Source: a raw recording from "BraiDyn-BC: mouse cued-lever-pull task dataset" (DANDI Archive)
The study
25 water-restricted, head-fixed mice were trained over 15 sessions to pull a lever with the right forelimb within 1 s of a tone and hold it for a water drop. The collection was made to relate cortex-wide activity to movement and to behavioural change during learning.

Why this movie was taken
It is one excerpt of many, not chosen for its content: training day 3, awake female VG1-GC#53 (VGluT1-Cre::Ai162, 113 days old). GCaMP6s in excitatory neurons is imaged through intact skull and reports population calcium, not single cells. Olfactory bulbs at top, visual cortex at bottom, left hemisphere left. Left panel: blue-excited fluorescence, fixed contrast. Right panel: blue minus violet dF/F against each pixel's 25th percentile in the clip, -5.0% (black) to +17.9% (white); some blood-flow signal remains on vessels. 199 frames, 0-59.4 s, about 0.3 s apart, each averaging 9 raw frames, so faster changes are blurred. Motion-corrected by the authors; no bleaching correction; spatial scale not recorded. Tones (0.2 s): 3.9, 15.1, 30.2, 37.4, 48.6 s (successful pulls), 25.4 s (pull too short). Water: 4.1, 15.4, 30.5, 37.7, 48.9 s. Longer pulls, with licking: 4.0-6.0, 15.3-16.6, 20.3-21.0, 30.3-31.9, 37.5-39.4, 41.3-42.4, 48.7-50.6 s; brief pulls also occur.

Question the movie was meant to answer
Does activity across the dorsal cortex change around tones, lever pulls, licking and water, and if so where and when?

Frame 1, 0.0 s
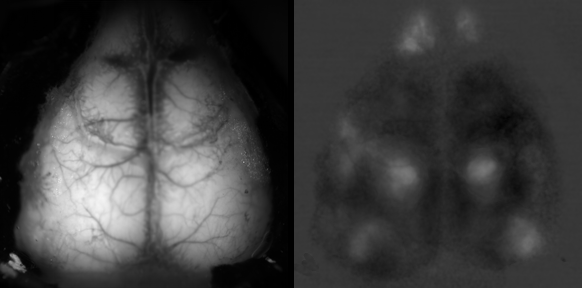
The dorsal cortex of an awake mouse is in a patchy, roughly bilateral state of ongoing activity nearly 4 s before the first tone. VGluT1-expressing excitatory neurons carry GCaMP6s, which brightens when spiking and synaptic input raise calcium. Each patch pools many cell bodies and their processes, and the indicator's slow decay means it also reflects roughly the preceding second. Raw fluorescence shows both hemispheres, with the midline sinus and surface vessels dark because haemoglobin absorbs light.

In the dF/F map, calcium is raised in paired medial parietal foci, probably hindlimb or trunk somatosensory cortex, and in both posterolateral visual regions, more strongly on the right. The olfactory bulbs are also active, perhaps with sniffing, and a weaker band runs along left lateral somatosensory cortex. Frontal motor cortex and much of right sensorimotor cortex sit at or below their own low baseline. No lever pull or lick is recorded and the load sensor shows an almost still body, so ongoing movement is an unlikely driver of the foci. Activity carried over from just before the clip, or spontaneous activity, is more likely.

The task should engage auditory input, forelimb motor and sensory cortex (mainly left, opposite the pulling limb), and orofacial areas during licking. The experiment asks whether these areas activate separately or as part of a cortex-wide rise.

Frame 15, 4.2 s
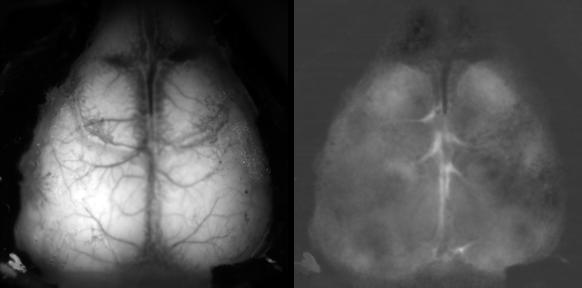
The cortex sinks into a quiet state, raises frontal motor cortex well before the tone, and then rises broadly as the trial begins. From about 0.6 to 2.4 s almost the whole dorsal cortex lies below baseline: the medial parietal foci fade within 0.6 s, and limb and parietal cortex keep falling toward the bottom of the displayed range. By 2.7 s both frontal, probably anterolateral motor, regions have jumped together to about 5-6%, and they stay high to the tone. Right visual cortex flares to about 13% at 3.3 s, with the left about half as strong, perhaps with eye movement or visual input.

The tone cannot cause this early rise. No lever pull or lick is recorded before it and the load sensor stays near a fifth of its session average, so gross movement is an unlikely cause too; motor preparation, withholding or a spontaneous state fits better. In a delayed-licking task, focal frontal activity remained after anticipatory movements were accounted for (PMC8285666). The parietal drop may reflect withdrawn movement feedback or inhibition.

By 4.2 s, just after tone, pull onset and water, nearly all of the dorsal cortex lies above baseline, parietal areas included, and frontal areas stand out less. Arousal and movement signals probably contribute, but the three events are too close to separate. The sinus and veins brighten sharply too, so residual blood signal or brain movement inflates part of this rise.

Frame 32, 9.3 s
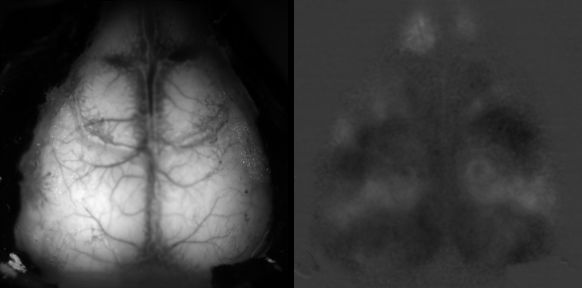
Activity shifts from the broad trial-onset rise to a bilateral parietal response that outlasts the pull. By 5.1 s paired medial parietal foci, probably hindlimb and trunk somatosensory cortex extending toward forelimb areas, have risen while frontal activity is waning. The left focus is about twice as strong at 6.0 s, which would fit the right forelimb's pull, but both brighten to a peak near 7.5 s, after release at 6.0 s, and the right matches the left by 8.4 s. GCaMP6s decay alone cannot explain growth after release; body movement, which the load sensor keeps above its session average until about 8 s, or sensory feedback probably adds drive.

A posterolateral band, perhaps posterior barrel or adjoining association cortex, joins on both sides. The olfactory bulbs switch from below baseline to raised by 5.4-6.0 s, perhaps with renewed sniffing. A brief pull at 8.4 s, without licking or tone, brings no broad rise: parietal cortex simply keeps dimming through it, so not every lever movement recruits the whole cortex.

By 9.3 s the foci have collapsed, leaving a weak posterior band and low lateral sensorimotor cortex, especially on the right; lost drive, inhibition or residual blood signal could contribute. The midline vessel signal faded early, so it does not account for the foci.

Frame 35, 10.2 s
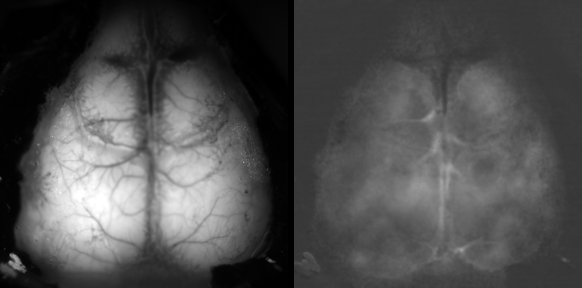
The cortex rises broadly again as the mouse makes a brief uncued pull with licking at 10.1 s, with no tone or water and after only a weak frontal phase. The posterior band and olfactory bulb signals fade by 9.6 s while paired frontal foci, probably motor cortex, emerge and sharpen by 9.9 s, though only to about 1.5% above baseline. Over the same frames the medial parietal foci sink slightly below baseline, the left first, suggesting inhibition or lost excitatory drive after their earlier peak.

At 10.2 s, just after the pull and first licks, nearly the whole dorsal cortex rises within one frame, with only the right parietal focus clearly lagging. The action itself, with its movement feedback and arousal, is the likely trigger. The sinus and large veins brighten most, however. That step is faster than typical neurally evoked blood flow, so brain motion, rapid vessel constriction or imperfect blood correction probably adds to it. The resemblance to the 4.2 s rise means that neither a tone nor a reward is needed for it.

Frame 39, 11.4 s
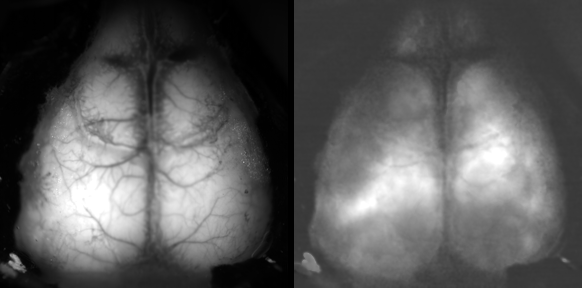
The broad rise becomes a strong somatosensory-parietal response as the mouse licks until 10.7 s and moves its whole body, with no tone or water. Excitatory populations in the left posterolateral band, perhaps posterior barrel or association cortex, lead at 10.5-10.8 s, and activity strengthens medially into left parietal cortex. On the right, lateral sensorimotor cortex rises first; the lagging parietal focus fills in only by 11.1 s, and by 11.4 s the peak lies at its anterolateral edge, probably limb somatosensory cortex. Frontal and lateral sensorimotor areas peak near 10.8 s and decline once licking stops, more on the left than the right, which fits orofacial drive. Visual areas rise less.

The vessel signal fades by 11.1 s as the cortex keeps brightening, so the artefact suspected at 10.2 s cannot explain this response. Staggered regional onsets also argue against a purely uniform arousal signal. The load sensor reads more than three times its session average over these seconds, so whole-body movement or postural adjustment, with sensory feedback, is the best-supported driver and far outlasts the brief pull. The olfactory bulbs dip at 10.8 s and rise by 11.4 s, perhaps with a change in sniffing, though blood signal could contribute.

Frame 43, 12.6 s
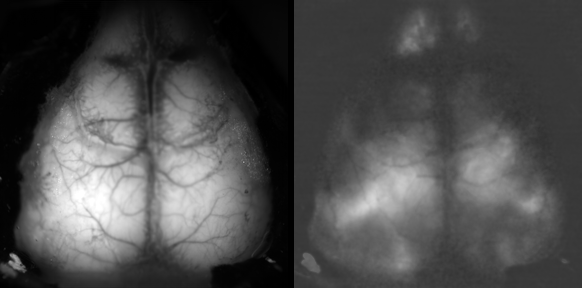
The somatosensory-parietal response peaks at 11.7 s and then withdraws from front to back, leaving posterior cortex active longest. At the peak, excitatory populations in the left posterolateral band and medial parietal cortex, and in right limb somatosensory cortex, are strongest. Lateral frontal areas then fall to about baseline by 12.3 s, and the parietal foci dim more gradually. Their fade over about 1 s could largely be GCaMP6s decay once drive stops, but the faster frontal loss suggests that drive there ended earlier, or that blood signal also contributes.

The right end of the posterolateral band, probably posterior barrel or association cortex, sharpens at 12.0-12.3 s, mirroring the left as it did after the first trial. A focus in left posteromedial visual cortex jumps to about 12% at 11.7-12.0 s and persists weakly; eye movement or visual input is possible. The olfactory bulbs hold at about 3-4% while the cortex declines, so they are not simply following a shared cortical signal; renewed sniffing is plausible. Licking and the brief pull ended by 10.7 s, but body movement was strong until about 12 s and then dropped to half its session average, so its feedback is the likelier driver of both the peak and the fade.

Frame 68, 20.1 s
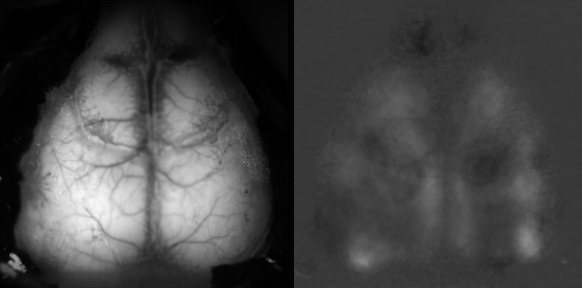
The cortex runs through a lopsided version of the sequence in the second trial, because only right parietal cortex falls low before each action. After the posterior response fades, both visual regions drop below baseline by 13.8 s. At 14.7-15.0 s, before or around tone onset and before the pull, frontal motor areas and right lateral sensorimotor cortex are raised while the right parietal focus sits near baseline; the left stays about 4-5% above it. Motor preparation or anticipation could explain this, and no licking precedes it.

From 15.6 s, during pulling and licking, most of the cortex rises, strongest in left medial parietal cortex, consistent with right-limb drive. The midline vessel signal rises too, so blood or motion contributes. Somatosensory-parietal activity peaks at 17.1 s, half a second after release, as the load sensor reads about twice its average, so body movement or feedback probably adds drive. By 18.9 s frontal areas are below baseline while left limb cortex and the posterolateral bands remain. The bulbs are low around both pulls and raised between them, perhaps reflecting sniffing.

At 20.1 s, just before an uncued pull, a weak frontal rise over a low right parietal focus accompanies paired midline strips, probably retrosplenial cortex, and posterolateral visual foci.

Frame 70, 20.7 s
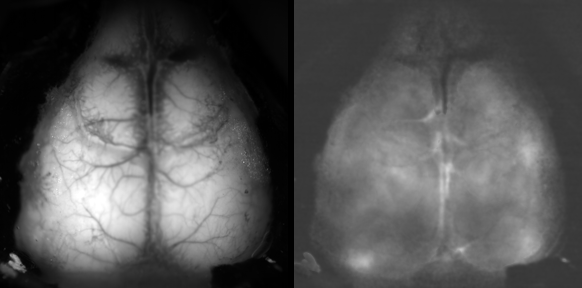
The cortex makes its broad bilateral rise at the onset of a self-initiated pull with licking, with no tone or water, so neither cue nor reward is needed for it. By 20.4 s, just after the pull begins at 20.3 s, excitatory populations across most of the dorsal cortex have risen. The frontal patches and retrosplenial strips lose their contrast as surrounding areas catch up.

By 20.7 s left medial parietal cortex is stronger, which fits right-limb drive. The right parietal focus lags, climbing from below baseline to clearly raised, while right lateral sensorimotor cortex sharpens into a focus, perhaps orofacial with licking. Medial visual cortex rises least. The posterolateral visual foci were already active before the pull and simply persist.

Part of the rise is probably not neuronal: the posterior sinus brightens while its anterior stretch darkens, and tissue outside the cortex changes too, suggesting motion or imperfect blood correction.

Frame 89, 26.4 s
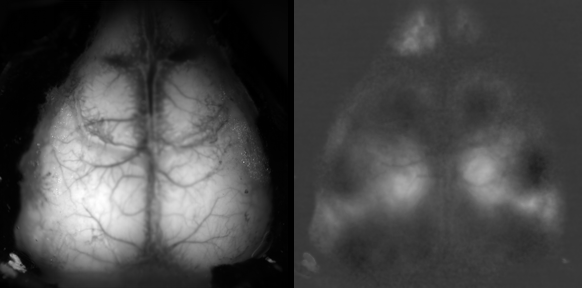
The cortex again follows its broad rise with a bilateral somatosensory-parietal response, and this one outlasts the pull by more than 5 s. By 21.6 s, just after release, excitatory populations in both parietal foci and the left posterolateral band are strong, while the sinus signal has gone. Lateral frontal activity is lost by 22.5 s and visual activity more slowly, leaving probable limb and trunk cortex and the posterior bands active. No lick is recorded after 21.2 s, but the load sensor stays near twice its session average, so sustained body movement probably maintains them.

The foci dim to about 8% at 24.6 s, then rebrighten to almost 12% by 25.5 s. GCaMP6s decay cannot produce that, so drive was renewed, probably by movement or posture. The climb begins by 24.9-25.2 s, before the 25.4 s tone, so the tone did not start it.

Around this failed trial, with a brief pull at 25.7 s and no licking, the broad rise does not appear: the cortex gains only about 1% on average, and frontal patches and visual cortex are low at 26.4 s. Tone plus a short pull is therefore not sufficient to evoke it. Right lateral sensorimotor cortex, raised at 20.7 s, is now lowest, which fits absent licking. The bulbs stay raised throughout, so their dip does not accompany every pull.

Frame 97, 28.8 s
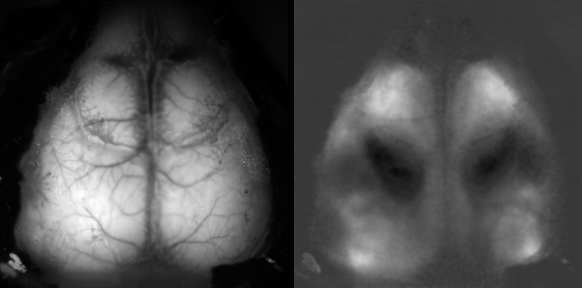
The cortex switches from its long somatosensory-parietal response to the frontal-raised, parietal-low state, and this is its clearest example so far. The parietal foci hold to 26.7 s, then fade as drive ends. By 27.6 s a trough opens lateral and anterior to them, in probable limb and lateral somatosensory cortex, and by 27.9 s it takes in the foci. Because activity drops below its own low baseline, ongoing drive has probably been withdrawn or inhibited; absorption by blood after the long response could deepen it.

Frontal motor patches emerge alongside the trough and keep strengthening to about 12% at 28.8 s. Retrosplenial strips and small posterolateral visual foci follow by 27.9 s, and the visual activity then spreads. The sinus stays dark, so a vessel artefact is unlikely to explain this pattern. The bulbs fade to baseline.

The next tone and longer pull are over a second away, no pull or lick is recorded here, and the load sensor falls to a fifth of its session average by 28 s. Lever movement, licking and gross body movement therefore do not explain the frontal rise, and the parietal trough fits a body that has gone still. Anticipation, withholding or spontaneous switching could drive the frontal patches; small whisker or face movements were not measured. At 28.8 s the trough is already shallower, but no broad rise has begun.

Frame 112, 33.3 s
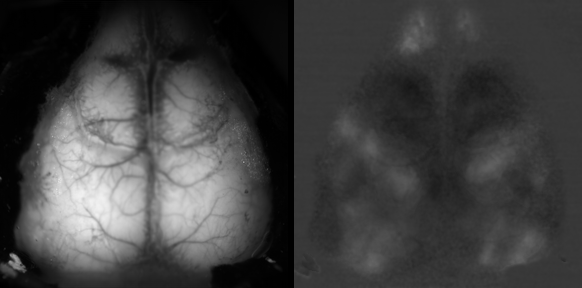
The cortex carries its frontal-raised state through the third rewarded trial, then hands over to somatosensory-parietal areas. By 29.4 s, before the tone, frontal motor populations reach about 14-16% and lateral sensorimotor, retrosplenial and visual populations have all strengthened, leaving only the parietal troughs low. Neither the cue nor recorded licking, pulling or body movement can drive this, because the animal is still and the licks start only at 30.3 s; anticipation or motor preparation is the likelier cause.

Lateral sensorimotor cortex, perhaps orofacial or whisker areas, already forms strong paired bands by 30.0 s, before tone and licking, while visual activity falls. After pull onset at 30.3 s the parietal foci cross above baseline within a frame or two, and by 31.2 s, during pulling and licking after water, the left has reached about 11% as frontal activity wanes. The left focus stays stronger through 31.8 s, fitting right-limb drive. The right matches it only by about 32.7 s, after release, mostly because the left decays, so little fresh right-hemisphere drive is needed. A narrow midline vessel signal at 31.2 s does not account for these foci.

The bulbs rise by 31.8 s, before release, perhaps with sniffing. By 33.3 s frontal cortex is below baseline and the parietal foci are fading.

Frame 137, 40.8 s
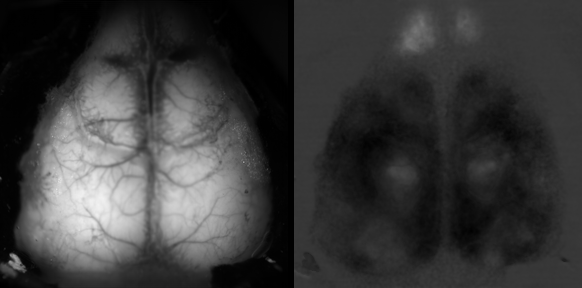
The cortex completes its frontal-to-parietal sequence around the fourth rewarded trial, then drops into a widespread low state. Both visual regions flare briefly at 34.2 s, the left to about 13%, and fall below baseline by 35.1 s; a second flare, stronger on the right at about 12%, peaks at 36.9 s and is fading by 37.2 s. These sub-second events come with no lever, lick or much body movement, so eye movement or visual input is likelier. Between them frontal motor populations rise from 34.5 s, weakly at first, while limb and parietal areas sink to the bottom of the displayed range. This 3 s lead with a still body fits anticipation or a spontaneous state, not a cue response.

At 38.4 s, during pulling and licking, lateral frontal and sensorimotor cortex is strongest, and left medial parietal cortex exceeds the right, fitting right-limb drive. The rise spares posterolateral cortex, so it is not uniform arousal; bright sinus and veins again signal contamination. Both parietal foci peak together at about 9% at 39.9 s, half a second after release, probably with sensory feedback.

By 40.8 s only weak parietal foci remain within a cortex mostly below baseline, probably from lost drive, inhibition or increased blood absorption. The bulbs stay raised, so dimming is not global. No frontal rise is visible 0.5 s before the next pull, so that state does not reliably lead pulls by this much.

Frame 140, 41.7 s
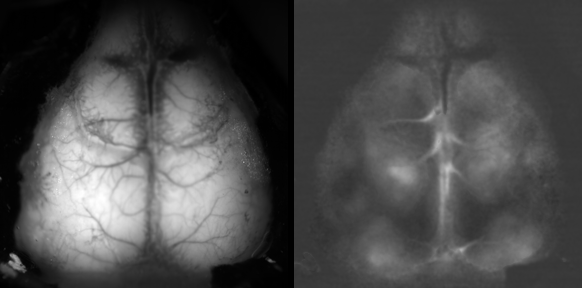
The cortex leaves its low state for a broad rise as the mouse makes another uncued pull with licking, this time without a preceding frontal-raised phase. By 41.1 s lateral sensorimotor cortex has sunk further and the right parietal focus has nearly gone, while the left focus persists and left visual cortex starts to rise. Around pull onset at 41.3 s, the left focus, probably limb or trunk cortex, strengthens, fitting right-limb drive, though frame averaging blurs whether it leads the movement.

Both visual regions are raised by 41.4 s, before frontal cortex rises clearly above baseline, so eye movement, visual input or arousal may contribute. By 41.7 s frontal and right limb areas have joined, but medial posterior and left posterolateral cortex lag, so the rise is not uniform. The bulbs dim, perhaps with altered sniffing. The sinus and its tributaries flare while the anterior sinus darkens, so motion or blood signal inflates the last step.

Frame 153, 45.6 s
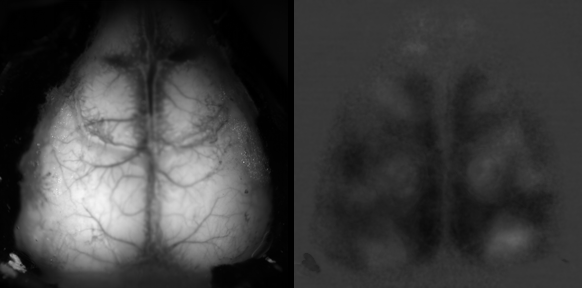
The cortex runs through its rise-to-parietal sequence twice, strongly with the longer pull and licking and more weakly with a brief pull. By 42.3 s, about at release, the right parietal focus has overtaken the left, and it strengthens to 42.6-42.9 s as frontal activity ends. Right-limb drive alone would not explain this; bilateral posture or movement feedback probably contributes. By 43.8 s most of the cortex is below baseline.

At 44.4 s frontal, parietal and visual populations rise again, just after a brief pull at 44.2 s with no tone, water or licking. The lever movement and its feedback are therefore the likely renewed drive, and licking is not needed. Lateral sensorimotor cortex gains least, which fits absent licking, and vessel signal is much weaker than at 41.7 s. The parietal foci outlast frontal activity at 45.0 s, then collapse by 45.6 s; such a fast, widespread drop suggests blood or motion adds to lost drive.

Visual cortex switches sides: the left stays active through 43.8 s while the right drops, then the right outlasts the left. Eye movements or visual input could cause this, and uniform arousal cannot. The bulbs brighten by 42.3 s and fade to near baseline by 45.6 s.

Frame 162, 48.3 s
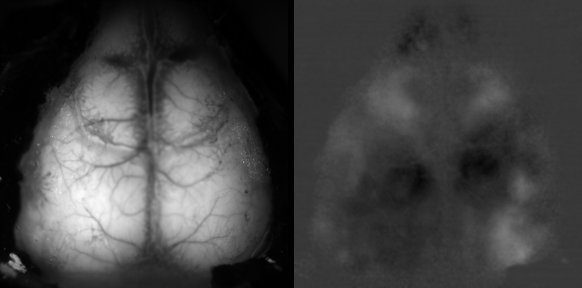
The cortex re-enters the frontal-raised, parietal-low state more than 2 s before the next tone, so neither cue nor longer pull triggers it. Frontal motor populations rise by 46.2 s, reaching about 5-7% at 47.1 s, as the parietal foci sink below baseline. The left trough opens first and the right deepens by 46.8-47.4 s, so drive is withdrawn or inhibited separately in each hemisphere. Vessels do not flare, which makes an artefact unlikely.

Frontal activity fades by 47.7-48.0 s, then returns at 48.3 s, just before the tone. A steadily building anticipation signal does not predict that dip. No lever or lick is recorded and the load sensor stays at a fifth of its session average, so bouts of gross movement are unlikely as well; a preparatory state that waxes and wanes, or spontaneous fluctuation, fits better.

Right visual cortex climbs to a strong peak around 46.8-47.4 s while the left stays weak and fades, suggesting lateralised visual input or eye-related activity. A separate right focus, perhaps posterior barrel or association cortex, is clearest at 48.0 s as visual activity wanes. The bulbs fall below baseline by 46.2 s and stay low, perhaps with altered sniffing.

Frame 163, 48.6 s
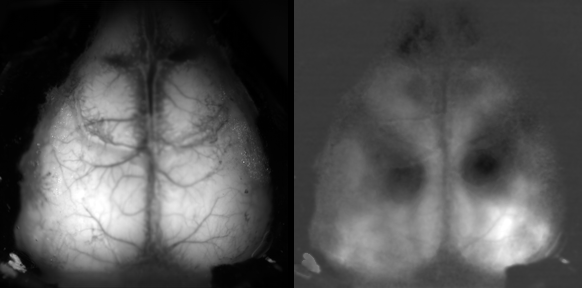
The cortex begins a posterior-led rise around the fifth rewarded tone, with visual rather than frontal or parietal populations dominating. Excitatory neurons across both visual regions jump within one frame. The right is stronger, building on its earlier activity, while the left recruits from near baseline. Retrosplenial strips and medial frontal cortex rise along the midline, and left lateral sensorimotor cortex brightens, but the lateral frontal patches do not strengthen.

The parietal troughs persist, the right deeper than the left, so drive to probable limb and trunk cortex lags behind. A purely uniform arousal signal would not spare them. The frame averages about 0.3 s that takes in the tone and the pull onset at 48.7 s, so it cannot show whether the rise comes before the movement. Arousal, eye movement or visual input could recruit visual and retrosplenial cortex, and a tone contribution is possible.

The sinus and veins stay relatively dark, unlike the earlier vessel flares, though brightening outside the cortex suggests some motion. The bulbs remain low.

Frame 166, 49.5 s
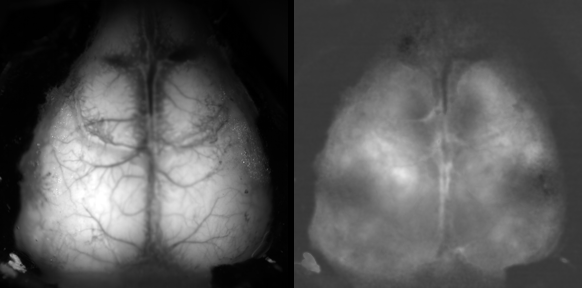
The cortex hands over from visual to sensorimotor populations as the mouse pulls, licks and receives water. By 48.9 s, just after pull onset, the rise has spread across most of the cortex while right visual cortex stays strongest. Both parietal foci have crossed above baseline, the left at about 6% and the right at half that and still darker than its surroundings, repeating the right-side lag of the 20.3 s pull. The sinus and its tributaries flare in the same step, so motion or blood signal again inflates it.

Visual activity falls by a third or more by 49.2 s, about as fast as GCaMP6s can decay, so visual drive has probably stopped abruptly. The vessel flare is still at its height then and parietal cortex is still climbing, so fading contamination does not explain the drop. A left parietal focus then emerges and by 49.5 s joins a strong band reaching anterolaterally, probably through hindlimb and forelimb cortex. It grows as the vessel signal fades and exceeds its right counterpart, fitting right-limb drive. Right lateral sensorimotor cortex also sharpens, perhaps orofacial with licking, while medial frontal cortex and the posterolateral bands stay comparatively low, arguing against uniform arousal.

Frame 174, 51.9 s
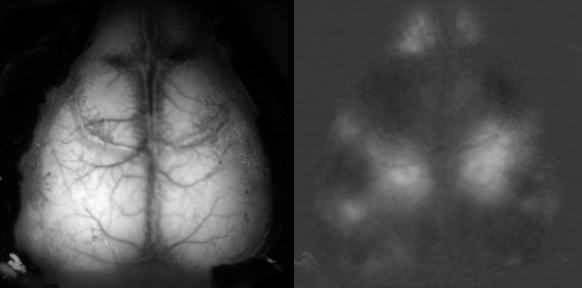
Somatosensory-parietal activity passes from left-dominant during the pull to right-dominant after release. Excitatory populations in the left limb band peak at about 49.8 s and are already dimmer by 50.4 s, although the lever is held until 50.6 s. Drive there may therefore follow the pulling movement more than the steady hold, although the midline vessel signal also fades then and a shared contaminant could exaggerate the drop.

The right parietal focus emerges by 50.4 s. By 51.0 s, just after release, it has jumped and spread anterolaterally into probable limb cortex, exceeding the left. Vessels stay dark and the left barely changes, so this is fresh right-hemisphere drive, probably from left-limb movement or postural feedback, and not GCaMP6s decay.

By 51.9 s lateral frontal and visual areas are near or below baseline, while the parietal foci and a left posterolateral focus persist. The bulbs switch on by 50.4 s, before release, again perhaps with sniffing.

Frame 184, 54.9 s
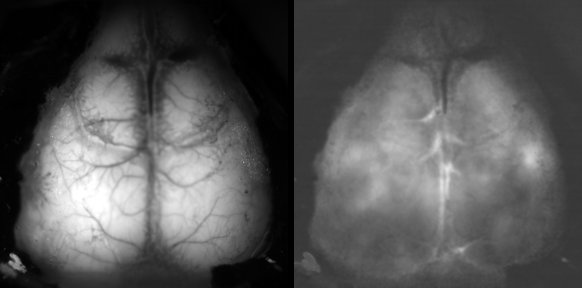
The cortex completes the full sequence again: somatosensory-parietal activity, a frontal-raised low state, then a broad rise that begins with a brief uncued pull and licking at 54.5 s. Both parietal foci strengthen again by 52.5 s, almost 2 s after release, and the posterolateral bands join on both sides. Drive was therefore renewed, probably by movement or posture, rather than merely decaying. By 53.4 s the foci have nearly collapsed, fast enough for GCaMP6s that blood absorption or motion may add to lost drive, and the bulbs fade too.

Frontal motor patches emerge by 54.0 s over parietal troughs, before any recorded pull or lick. Visual cortex sinks with them, unlike in most earlier examples, so visual recruitment is not a fixed part of this state.

The rise starts at 54.6 s, and by 54.9 s it takes in most of the cortex, with a sharp right lateral focus, probably whisker or orofacial cortex, and a broader left lateral band. Visual areas rise less. Licking, recorded from 54.5 s, fits the lateral foci, and the pull and arousal could add to the spread; no tone or water is involved. The flaring sinus and veins, with the anterior sinus dark, indicate that motion or blood signal inflates it.

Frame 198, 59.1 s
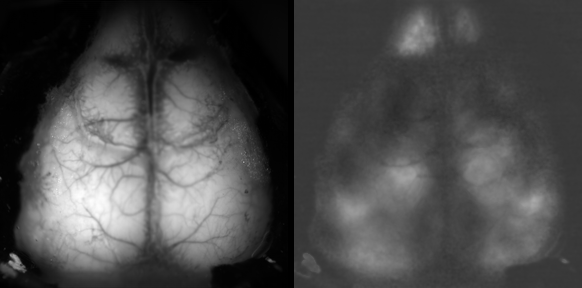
The cortex finishes another frontal-to-parietal sequence during a bout of uncued licking and short pulls, and the 54.9 s rise proves to have a strong neuronal part. By 55.5 s the sinus flare has gone, yet frontal motor and lateral, probably whisker or orofacial, populations form sharp bilateral foci, strongest in right lateral cortex. Licking up to 55.3 s is the likely driver, because the lateral foci fade soon after it stops.

By 56.4 s, after a 0.5 s pull from 55.7 s, activity has moved into probable limb and trunk cortex on both sides and the bulbs are rising. It stays high to 58.5 s over low lateral frontal cortex; GCaMP6s decay would not hold such a plateau. Another brief pull at 57.1 s and a load sensor at more than twice its session average point to movement or postural feedback sustaining it.

By 59.1 s limb cortex has dimmed, its anterolateral parts most, while both visual regions rise and the posterolateral bands persist. This opposite change is a posterior shift, not uniform decay. Across the clip, each broad rise with a vessel flare began within a few tenths of a second of a recorded pull with licking, cued or not, so it tracks the action and its movement more than tone or reward.

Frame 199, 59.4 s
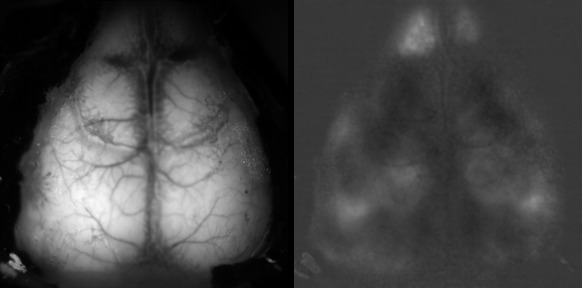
The cortex ends the clip by dropping most of its activity within one frame, leaving the posterolateral bands as the main cortical signal. Excitatory populations in limb and parietal cortex dim to weak paired remnants, lateral frontal areas sink further below baseline, and both visual regions fall back to about baseline. The bands, perhaps posterior barrel or association cortex, hold up best on both sides, as they did after the responses near 12 and 19 s, so drive there probably outlasts drive to limb cortex. A left lateral focus, perhaps whisker or orofacial, also stands out against this loss, and the bulbs stay raised, so this is not global dimming.

GCaMP6s decay alone is unlikely to explain such a steep fall, so motion or blood signal probably adds to lost drive; tissue outside the cortex changes too. Because the visual rise at 59.1 s has already vanished, it was not the start of a sustained posterior shift and may have been partly artefact.

